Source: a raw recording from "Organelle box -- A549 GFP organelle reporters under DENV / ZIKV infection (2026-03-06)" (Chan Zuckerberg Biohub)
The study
Live human lung adenocarcinoma A549 cells, each well carrying one GFP-tagged organelle marker, were imaged in 3D every 6 h on a spinning-disk confocal under four conditions: two uninfected replicate wells, Dengue virus and Zika virus. The collection allows organelles and cell shape to be compared between conditions.

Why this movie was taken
It is one field of an uninfected control well (B6), one of 17 uninfected fields with this marker; it was not chosen for what it shows and may be uneventful. Left: GFP-tagged PEX3, a peroxisome marker, as a maximum projection that may not span the whole cell depth (gamma 0.7, fixed contrast; the brightest parts can saturate). Right: label-free phase of the same field, one plane, reconstructed from brightfield. Scale 0.353 µm per pixel. Only 4 frames, at 0, 6, 12 and 18 h after the first; cells can move, divide or detach unseen between them. No virus was added to this well. Bleaching, drift and focus are not corrected. Nucleus and membrane predictions are not shown.

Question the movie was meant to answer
Without virus, what do the PEX3 signal, its distribution and level in different cells, and the cells' shape, number and position look like over 18 h, and does any of it change?

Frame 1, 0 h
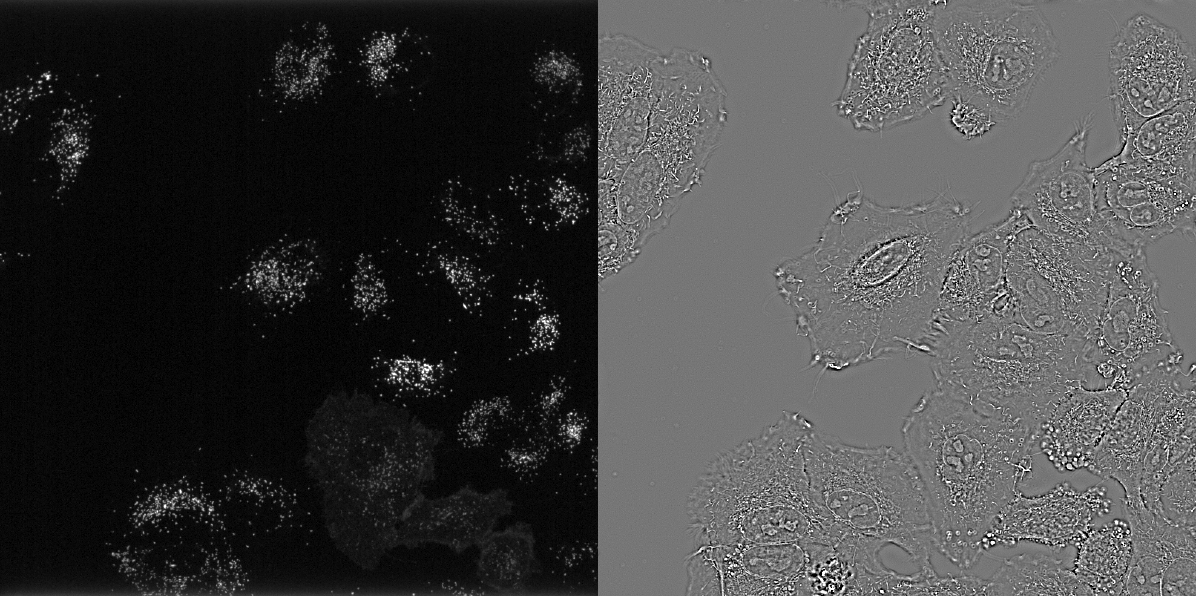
These A549 cells, an epithelial line from human lung adenocarcinoma, are carrying out ordinary peroxisome maintenance with no virus present. PEX3 sits in the peroxisomal membrane, where it docks PEX19, the chaperone that delivers new membrane proteins. Peroxisomes break down very-long-chain fatty acids, make ether-lipid precursors and handle hydrogen peroxide; in other work they also host MAVS antiviral signalling, so this well provides the baseline for the infected ones.

Most cells hold many separate PEX3-positive peroxisomes, gathered around or beside the nucleus and thinning toward the periphery, as expected for organelles positioned along microtubules. Some clusters curve around a dark area, probably the nucleus. The cells form flat, adherent islands with open substrate between them; one broad cell at an island's edge extends ruffled margins and fine fibres. Two small, granular, compact bodies may be dying cells or remnants.

Three neighbouring cells differ: PEX3 fills their cytoplasm as a faint haze, with only dim puncta. One is large and well spread, while the other two are smaller and granular, so poor health alone does not explain it. Perhaps they are related cells that target the tagged protein inefficiently or have fewer mature peroxisomes. The later frames can test whether this state persists.

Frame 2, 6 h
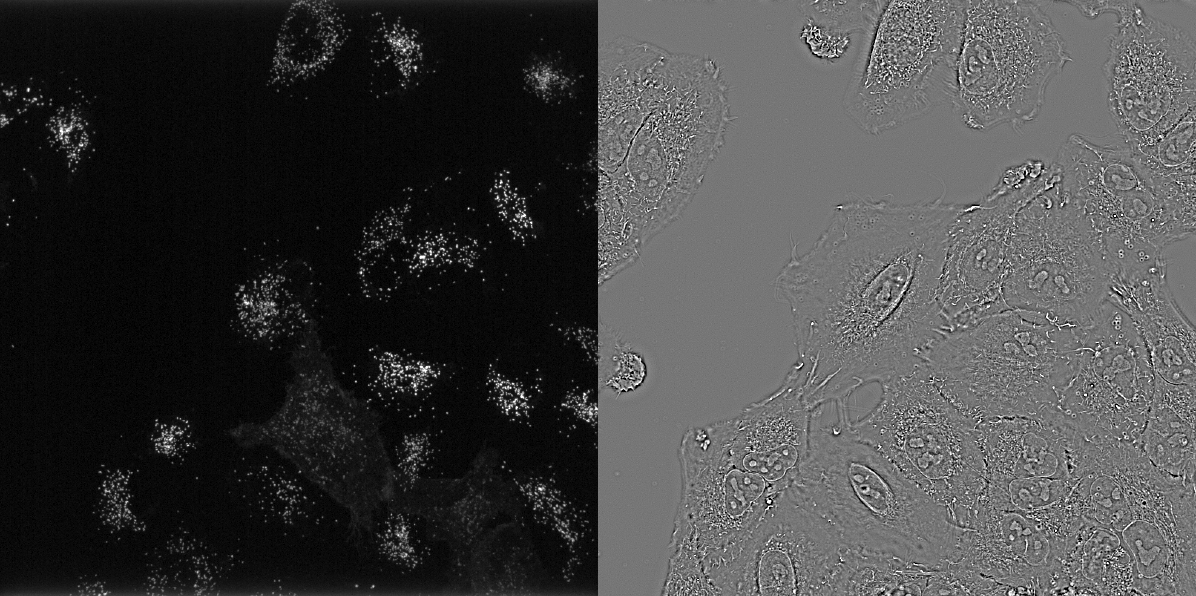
The A549 sheet is spreading into open substrate, and one of its cells has probably divided. Cells have closed most of the bay between the broad edge cell and the lower island and filled the gap beside the smaller hazy cells, raising cover from about 68% to 75% of the field. In the lower island, one nucleus capped by a broad PEX3 arc has given way to two touching nuclei, each with a compact peroxisome cluster. The clusters carry nearly equal PEX3 signal, together close to the arc's total. This fits a mother sharing peroxisomes between daughters; in other mammalian lines peroxisomes gather at the spindle poles (PMC2633614). Mitosis itself fell between frames, so a neighbour moving in remains possible.

The large hazy cell has gone from broad to angular, with one arm reaching toward the broad edge cell, probably by uneven protrusion and retraction. Its PEX3 remains a haze with dim puncta, and the smaller hazy pair is now flatter and wider, without its granular margins. That favours a lasting difference in PEX3 targeting or peroxisome content over failing health, though free GFP cleaved from the tag could look similar.

Elsewhere, peroxisomes stay separate and near nuclei; in one upper cell they now ring a dark nuclear area. Rounded granular bodies lie in different places, consistent with loosely attached dying cells or remnants, but six-hour gaps prevent tracing them.

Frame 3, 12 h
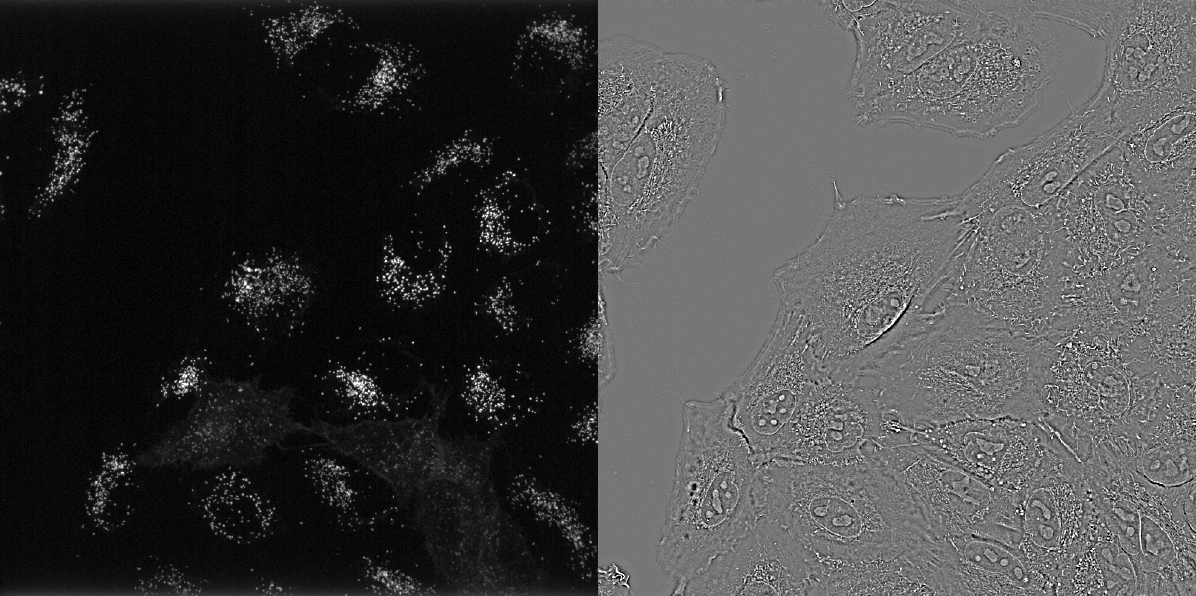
The A549 sheet keeps closing up, and the PEX3-hazy state has probably passed through a cell division. Three hazy cells at 6 h are now four, judged by their nuclei and haze. Two overlap low in the sheet, their nuclei within about 10 µm of where the small pair's lay. The other two flank the large hazy cell's former position, one about 30 µm toward the open substrate and one about 20 µm the other way. Each covers clearly less area than that cell did, and thin strands still join them. Two daughters of the large cell that crawled apart would explain this best, though mitosis was not caught and a hazy cell could have entered from outside the field. All four are well spread with faint puncta, so a stable, perhaps inherited, difference in PEX3 targeting or peroxisome content fits better than dying cells.

The small opening below the broad edge cell is now covered by flat cells, probably by protrusion and crawling. The two cells of the upper island share a smoother, broader margin.

Elsewhere peroxisomes remain numerous and similarly bright one by one, but their arrangement shifts: the upper cell's ring is now a one-sided cluster, while a lower cell's peroxisomes encircle its nucleus. Such rings therefore look like changeable positioning, without virus.

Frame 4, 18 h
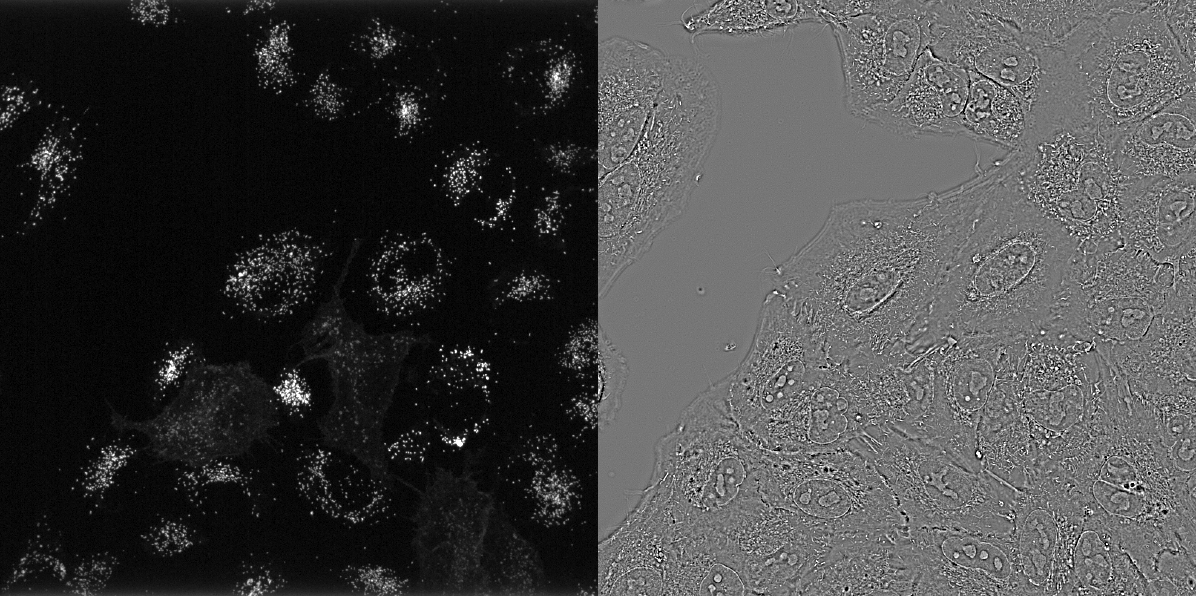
The A549 sheet becomes more crowded and continuous, and its total PEX3 signal rises with it. Cells now cover about 82% of the field, the upper island has joined the main sheet, closing the channel between them, and another cell reaches in from outside. Where two cells lay at 12 h, phase now shows about four nuclei, with four smaller peroxisome clusters. Two small, touching neighbours look like daughters, but with no mitosis caught, cells crawling in could also explain the increase. PEX3 signal is about 1.6 times its 0 h level, with about 30% more resolved puncta but only slightly brighter ones. More cells in view and growth in peroxisome content could both contribute; the broad edge cell's own signal has risen by roughly half, although focus may add to that.

Four hazy cells persist, two of them overlapping low in the sheet. The middle one has shifted about 20 µm toward the broad edge cell and extends a long, thin process, with a strand trailing toward the lower two. Such active shape change, with faint puncta retained, again argues against dying cells.

Peroxisomes keep repositioning: a U-shaped group now encircles a nucleus, and a former one-sided cluster has become a ring. One cell shows sparser, coarser, brighter puncta, probably clumped peroxisomes, showing that such patterns can arise without virus.

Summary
Uninfected A549 cells maintained many separate peroxisomes while their epithelial sheet spread, became more crowded and probably divided. PEX3 helps insert proteins into the peroxisomal membrane. In most cells it marked bright puncta near the nucleus, where microtubule-based transport probably positions them.

At 0 h, the cells formed islands with open substrate between them. By 6 h, the bay below the broad edge cell and the gap beside two small, granular hazy cells had largely closed, and by 12 h flat cells covered the last opening there. By 18 h, the upper island had joined the main sheet, and about four nuclei lay where two had been. Cell cover rose from about 68% to 82% of the field. Crawling and unseen divisions could both contribute; the clearest probable division came before 6 h, when two touching nuclei with nearly equal PEX3 clusters replaced one nucleus and its arc. The left island kept nearly the same margin, so spreading was uneven.

Peroxisomes shifted between one-sided clusters and perinuclear rings without loss of PEX3. A few cells instead carried PEX3 as a faint haze with dim puncta in every frame, despite large changes in shape; they numbered three at 0 and 6 h and four from 12 h.

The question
This movie answers the question partly. All four frames show punctate, mostly perinuclear PEX3. The field's total signal rose about 1.6-fold over 18 h, with about 30% more resolved puncta and only slightly brighter ones. Three other uninfected fields rose about 1.4- to 1.7-fold, so a rise is usual without virus. More cells in view, growth within cells and focus could all contribute. Arrangement in individual cells changes, clearest from 12 to 18 h, and levels differ strongly between cells. Cells change shape, move and fill space.

Six-hour gaps prevent reliable tracing of identities, divisions or detachment. Saturation, uncorrected bleaching and focus, and incomplete depth limit level comparisons. A few control fields cannot establish normal variation or show how virus would change it.

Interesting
1. A PEX3-hazy minority persists from 0 to 18 h, its cytoplasmic haze standing far above that of ordinary neighbours. The large hazy cell was probably replaced by two hazy daughters between 6 and 12 h, which would make the state heritable. These cells might mislocalise tagged PEX3, contain free GFP or few mature peroxisomes, or be stray cells of another GFP line. I am confident the pattern persists, moderately confident of the division, and unsure of the cause. Staining for PEX14 and catalase, a GFP immunoblot of sorted cells and genotyping could separate these.

2. Peroxisomes alternate between rings and one-sided clusters, possibly following centrosome position or migration. The rearrangement is fairly clear across the field; the link is a guess. Imaging every few minutes with microtubule and centrosome labels, with and without brief nocodazole, would test it.

3. At 18 h, one cell has sparse, coarse, bright PEX3 puncta, the brightest of them saturated and so perhaps looking larger than they are. Its peroxisomes may be clumped, enlarged through poor fission, or being cleared by pexophagy. The appearance is clear but occurs in one frame, so confidence in any mechanism is low. Super-resolution imaging with DRP1 and LC3 labels, and counts across all uninfected fields, would help.

